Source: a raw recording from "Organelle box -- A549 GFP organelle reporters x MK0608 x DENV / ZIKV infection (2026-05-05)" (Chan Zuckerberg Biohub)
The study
Live A549 human lung adenocarcinoma cells carrying one GFP organelle marker and one mCherry virus reporter are imaged in 3D every 6 h on a spinning-disk confocal, with or without dengue or Zika virus, and with the replication inhibitor MK-0608 or its solvent DMSO.

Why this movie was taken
It is one of 16 fields of well F4 (Zika virus, DMSO) in a systematic collection; it was not chosen for what it shows. The listed comparisons with this marker are uninfected wells, with DMSO or 30 µM MK-0608. Top left: GFP-TOMM20 (mitochondrial outer membrane), maximum projection that may not span the whole cell depth. Top right: label-free phase, one plane. Bottom left: mCherry pAL17, a ZIKV translocation sensor; from general knowledge, such sensors are ER-anchored and can enter the nucleus when cut by viral protease. Bottom right: merge, GFP green, mCherry magenta. Four frames, at 0, 6, 12 and 18 h after the first; filming began a few hours after virus was added, dose not given. 0.353 µm per pixel. Fluorescence is shown with gamma 0.7 and fixed contrast; bright parts can saturate. Bleaching, drift and focus are uncorrected. Cells can move, divide or detach unseen between frames.

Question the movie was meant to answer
Do the sensor's distribution, the mitochondria or the cells' appearance change over 18 h in this virus-treated well, and if so when and in which cells?

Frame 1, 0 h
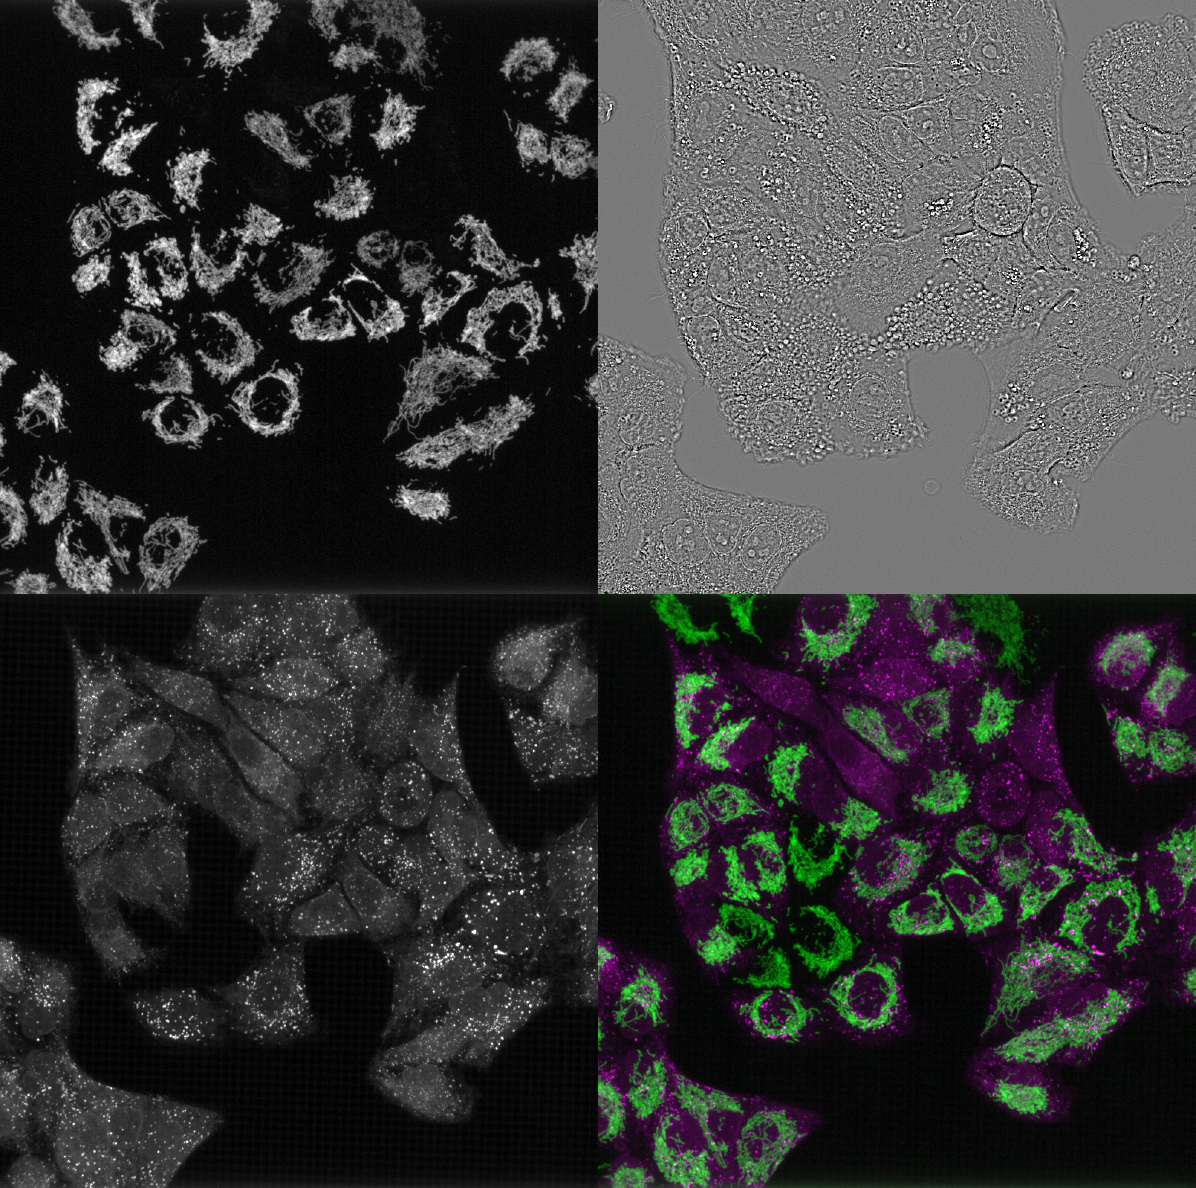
These A549 cells, an epithelial line from a lung tumour, grow as cohesive islands with open edges. Their mitochondria, marked by GFP-TOMM20, constantly fuse, divide and move along microtubules while supplying ATP and supporting antiviral signalling. Zika virus, an RNA virus, translates its polyprotein and copies its genome on remodelled ER, where its NS2B-NS3 protease cuts viral and some host proteins. If pAL17 works like other ER-anchored sensors, that cutting would free mCherry to enter the nucleus, so the experiment asks which cells develop protease activity and whether their mitochondria or shape change with it.

At this point most cells look intact and spread. Their mitochondria form dense, largely filamentous networks around or to one side of the nucleus, with a few shorter pieces at the periphery. The sensor lies mostly as a diffuse haze with bright puncta, perhaps aggregates or lysosomal mCherry, and no nucleus stands out unambiguously above its cytoplasm. Expression is mosaic: some cells with mitochondrial label lack visible sensor and so cannot report infection, while others show the reverse. One rounded cell inside the main island may be entering division, and several neighbours are packed with granules, possibly lipid droplets or vesicles. Neither identifies infection, so early infection remains possible but unproven.

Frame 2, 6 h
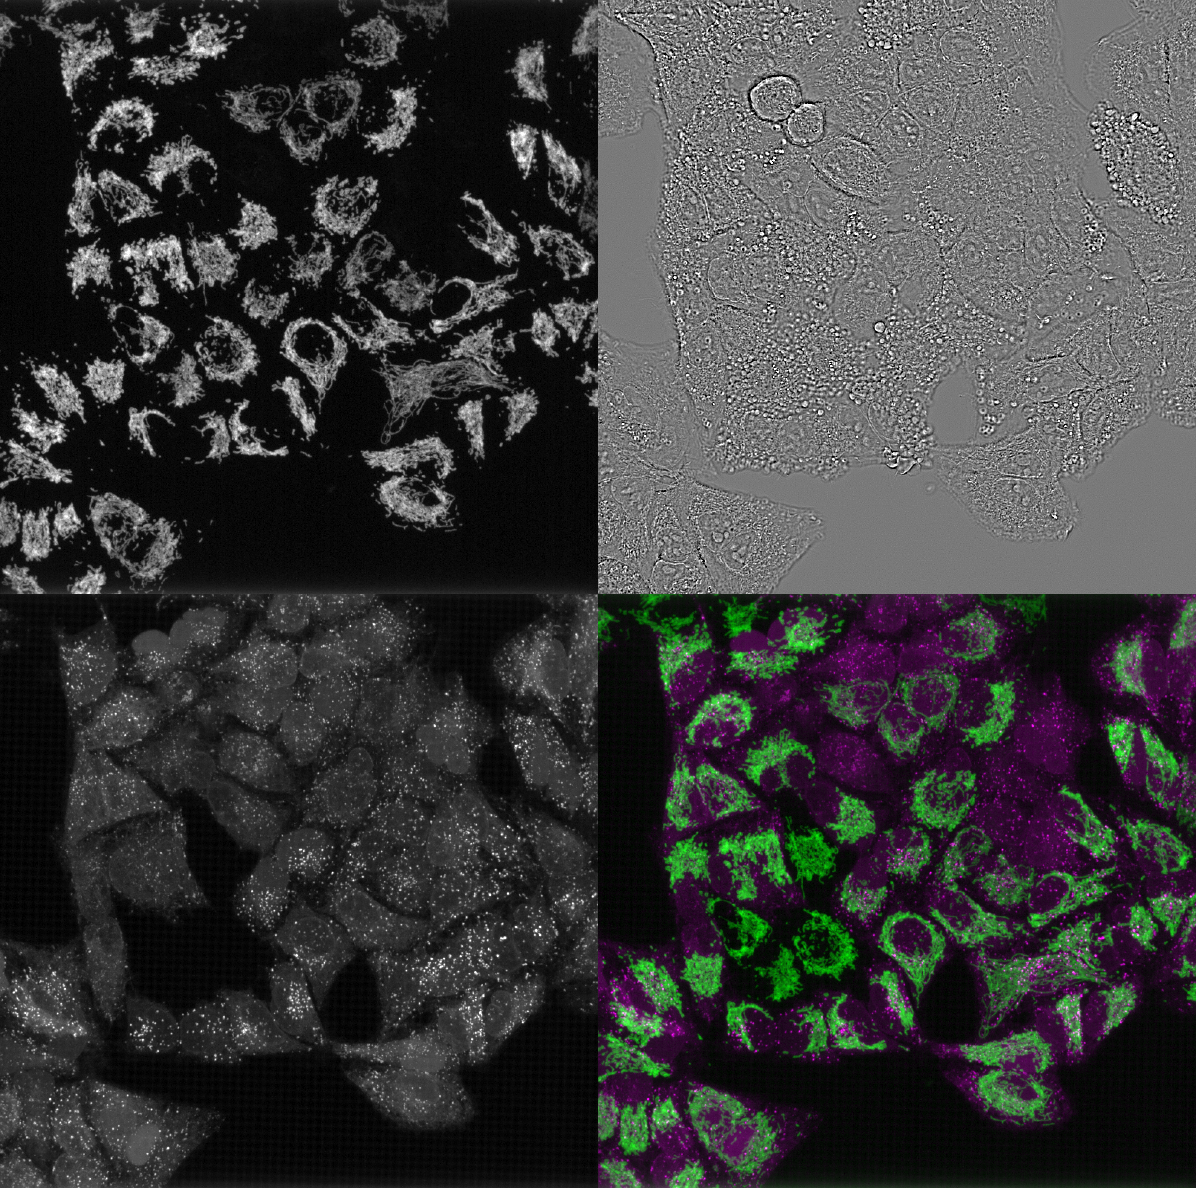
The A549 cells keep migrating and spreading, and a few may now be showing the first protease activity. In a spread cell of the lower-left island, mCherry fills a smooth, nucleus-sized disc that stands out above its cytoplasm, as expected if viral protease has freed the sensor. Other cells, including some near the top of the main island, show similar but less certain discs; cell thickness could also produce them in a projection. Most cells still show haze and puncta.

The main island's two lower lobes have met, enclosing a small gap. Mitochondria remain mostly filamentous, although some cells hold shorter pieces, so no general fragmentation accompanies the sensor change. The earlier rounded cell is no longer visible at its site, while two touching round cells lie elsewhere, perhaps dividing or detaching. A cell at the right is now packed with vesicles, possibly from stress or lipid storage; this does not identify infection.

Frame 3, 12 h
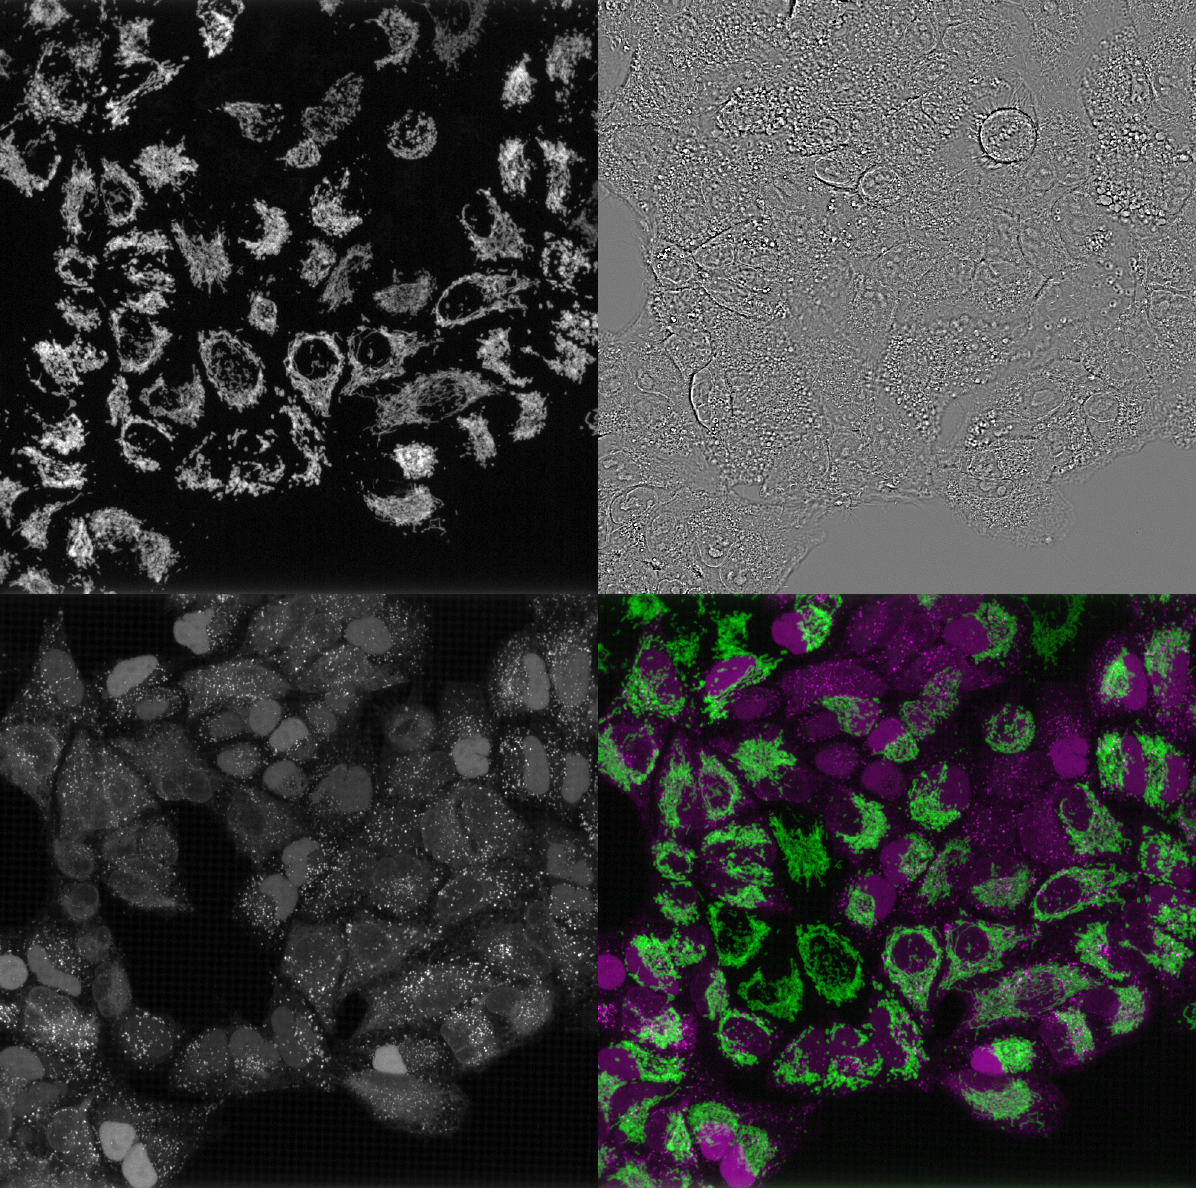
Sensor cleavage has probably become widespread but asynchronous, as Zika protein synthesis raises protease activity in more cells. mCherry now fills about thirty nuclei smoothly, typically at twice the surrounding cytoplasm: two adjacent nuclei in the lower-left island, where one disc stood out at 6 h, one in the bulge at the main island's lower edge, a cluster near its top, and others along both sides. This strengthens the earlier reading. Many neighbours keep the sensor in cytoplasmic haze and puncta, perhaps because they were infected later or not at all. Some positive nuclei are already indented or bean-shaped, possibly because replication membranes gather on one side of the nucleus, as described in Zika-infected A549 cells (PMC13288479).

Mitochondria respond unevenly. In the bulge, the positive cell's network is compacted beside its nucleus, while three cells along the main island's lower edge, whose nuclear signal is weaker, hold shorter, clumped pieces. Other cells remain filamentous, so sensor release does not require general fragmentation. One newly rounded cell is very probably in metaphase: retraction fibres still tie it to the substrate, a plate crosses its middle where the sensor is excluded, and short mitochondria scatter around it. Migration and spreading have narrowed the gaps between islands, without widespread cell loss.

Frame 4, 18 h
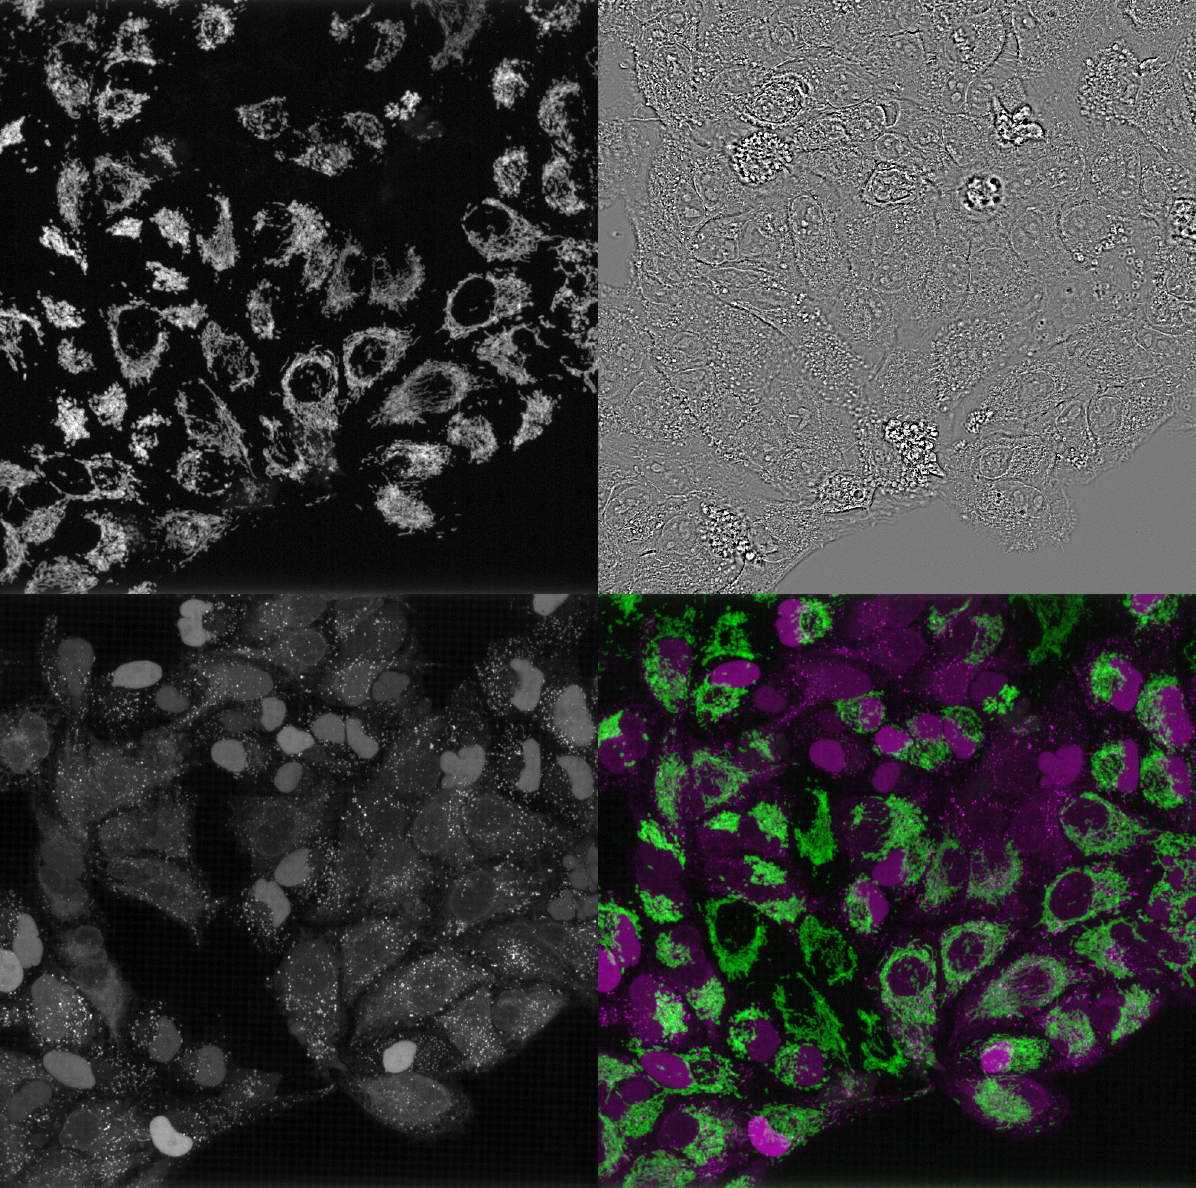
Zika infection has probably advanced mainly in cells that were already positive, and some cells are now dying. Filled nuclei become only modestly more numerous, but they shine brighter against emptier cytoplasm: the cluster near the main island's top, already positive at 12 h, now stands out more strongly. Continued cleavage and nuclear import would do this, while many neighbours still hold haze and puncta. Several nuclei have deepened from ovals or shallow notches into crescents, with mitochondria beside or within the hollow, consistent with a replication compartment pressing on them.

Several cells have shrunk into blebbed, granular remnants, suggesting apoptosis. One lies where one of the lower-left pair of bright nuclei sat; only one such nucleus remains nearby, so its partner probably died and lost its mCherry. Two others lie at the lower edge, where cells held short, clumped mitochondria and only weak nuclear sensor at 12 h, so their altered mitochondria may have preceded death. Uninfected fields show very little such collapse, which favours a link to infection without proving it.

The metaphase cell is gone and a blebbed remnant with clumped mitochondria lies near its site, so it may have died during or soon after mitosis. The bulge's positive cell survives with a less compact network, so that compaction was not a final state. Many sensor-cytoplasmic cells keep filaments; tight mitochondrial clumps in cells on the left resemble those there earlier and in uninfected fields.

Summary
A549 cells grow as migrating epithelial islands, and their mitochondria normally form networks around the nucleus. In this Zika-treated well, viral RNA is probably being translated and copied on the ER. If pAL17 works like similar sensors, viral protease then frees mCherry to enter nuclei; in one such sensor, dengue did this from about 8 h after infection (PMC9640912).

At 0 h the cells held the sensor as cytoplasmic haze and puncta, and mitochondria were largely filamentous. By 6 h a few nuclei, most convincingly one in the lower-left island, stood out modestly. By 12 h about thirty nuclei were clearly filled, while their neighbours were not, so release was asynchronous. At 18 h there were only somewhat more, but they were brighter over emptier cytoplasm, several had become crescent-shaped, and several cells had shrunk into blebbed remnants, probably apoptotic.

Mitochondria changed unevenly: some cells held compact or clumped networks and others kept filaments. Meanwhile the islands spread and narrowed the gaps between them. Protease activity fits the sensor change best, but infection itself is not labelled here.

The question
Largely answered for the sensor. Its distribution clearly changes: possible nuclear entry at 6 h, unmistakable at 12 h, stronger and slightly more extensive at 18 h. It occurs in the lower-left island, the bulge at the main island's lower edge, the cluster near its top, and cells at its right. Another field of this well does the same, while four uninfected fields, three with DMSO and one with MK-0608, never do. Many sensor-expressing cells never show it, and cells without sensor cannot report.

Cell appearance changes mainly at 18 h, with deeper nuclear crescents and dying cells; the other infected field also shows collapsed cells then, and the uninfected fields very few. Mitochondria change in individual cells, at 12 and 18 h, but compact networks and short pieces also occur in uninfected cells, so no general mitochondrial response is established. Six-hour gaps make many cells hard to follow, the fields come from single wells, and no infected well with MK-0608 was available here to show that replication is required.

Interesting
1. Positive nuclei become crescent-shaped around mitochondria (12–18 h). In Zika- and West Nile-infected A549 cells, replication vesicles gather on one side of the nucleus, and in West Nile infection mitochondria condense with them (PMC13288479); that could indent the nucleus. I am confident of the shape, moderately of the cause, since some uninfected nuclei are also kidney-shaped. Stain fixed cells for double-stranded RNA, NS3, ER and lamin.

2. Vesicle packing is transient and probably not an infection sign. At the right, cells packed with vesicles at 6 and 12 h have largely lost them by 18 h although their nuclei stay filled, and uninfected fields contain similar vesicle-packed cells. Confidence is moderate, because phase shows one plane and identity is uncertain. Image lipid-droplet and lysosome dyes every 30 min, with uninfected controls.

3. Dying cells do not simply match bright nuclei. Remnants at the lower edge replace cells with weak nuclear sensor but short, clumped mitochondria; another lies near the cell in metaphase at 12 h; several bright nuclei survive to 18 h. Mitochondrial change may mark coming death better than sensor brightness, and mitosis may be vulnerable. Elsewhere, unmodified A549 cells given a low Zika dose kept their confluency for six days (PMC7349056), so this early death deserves explaining. Confidence is low to moderate. Track cells every 15 min with caspase and DNA dyes, then stain viral antigen.

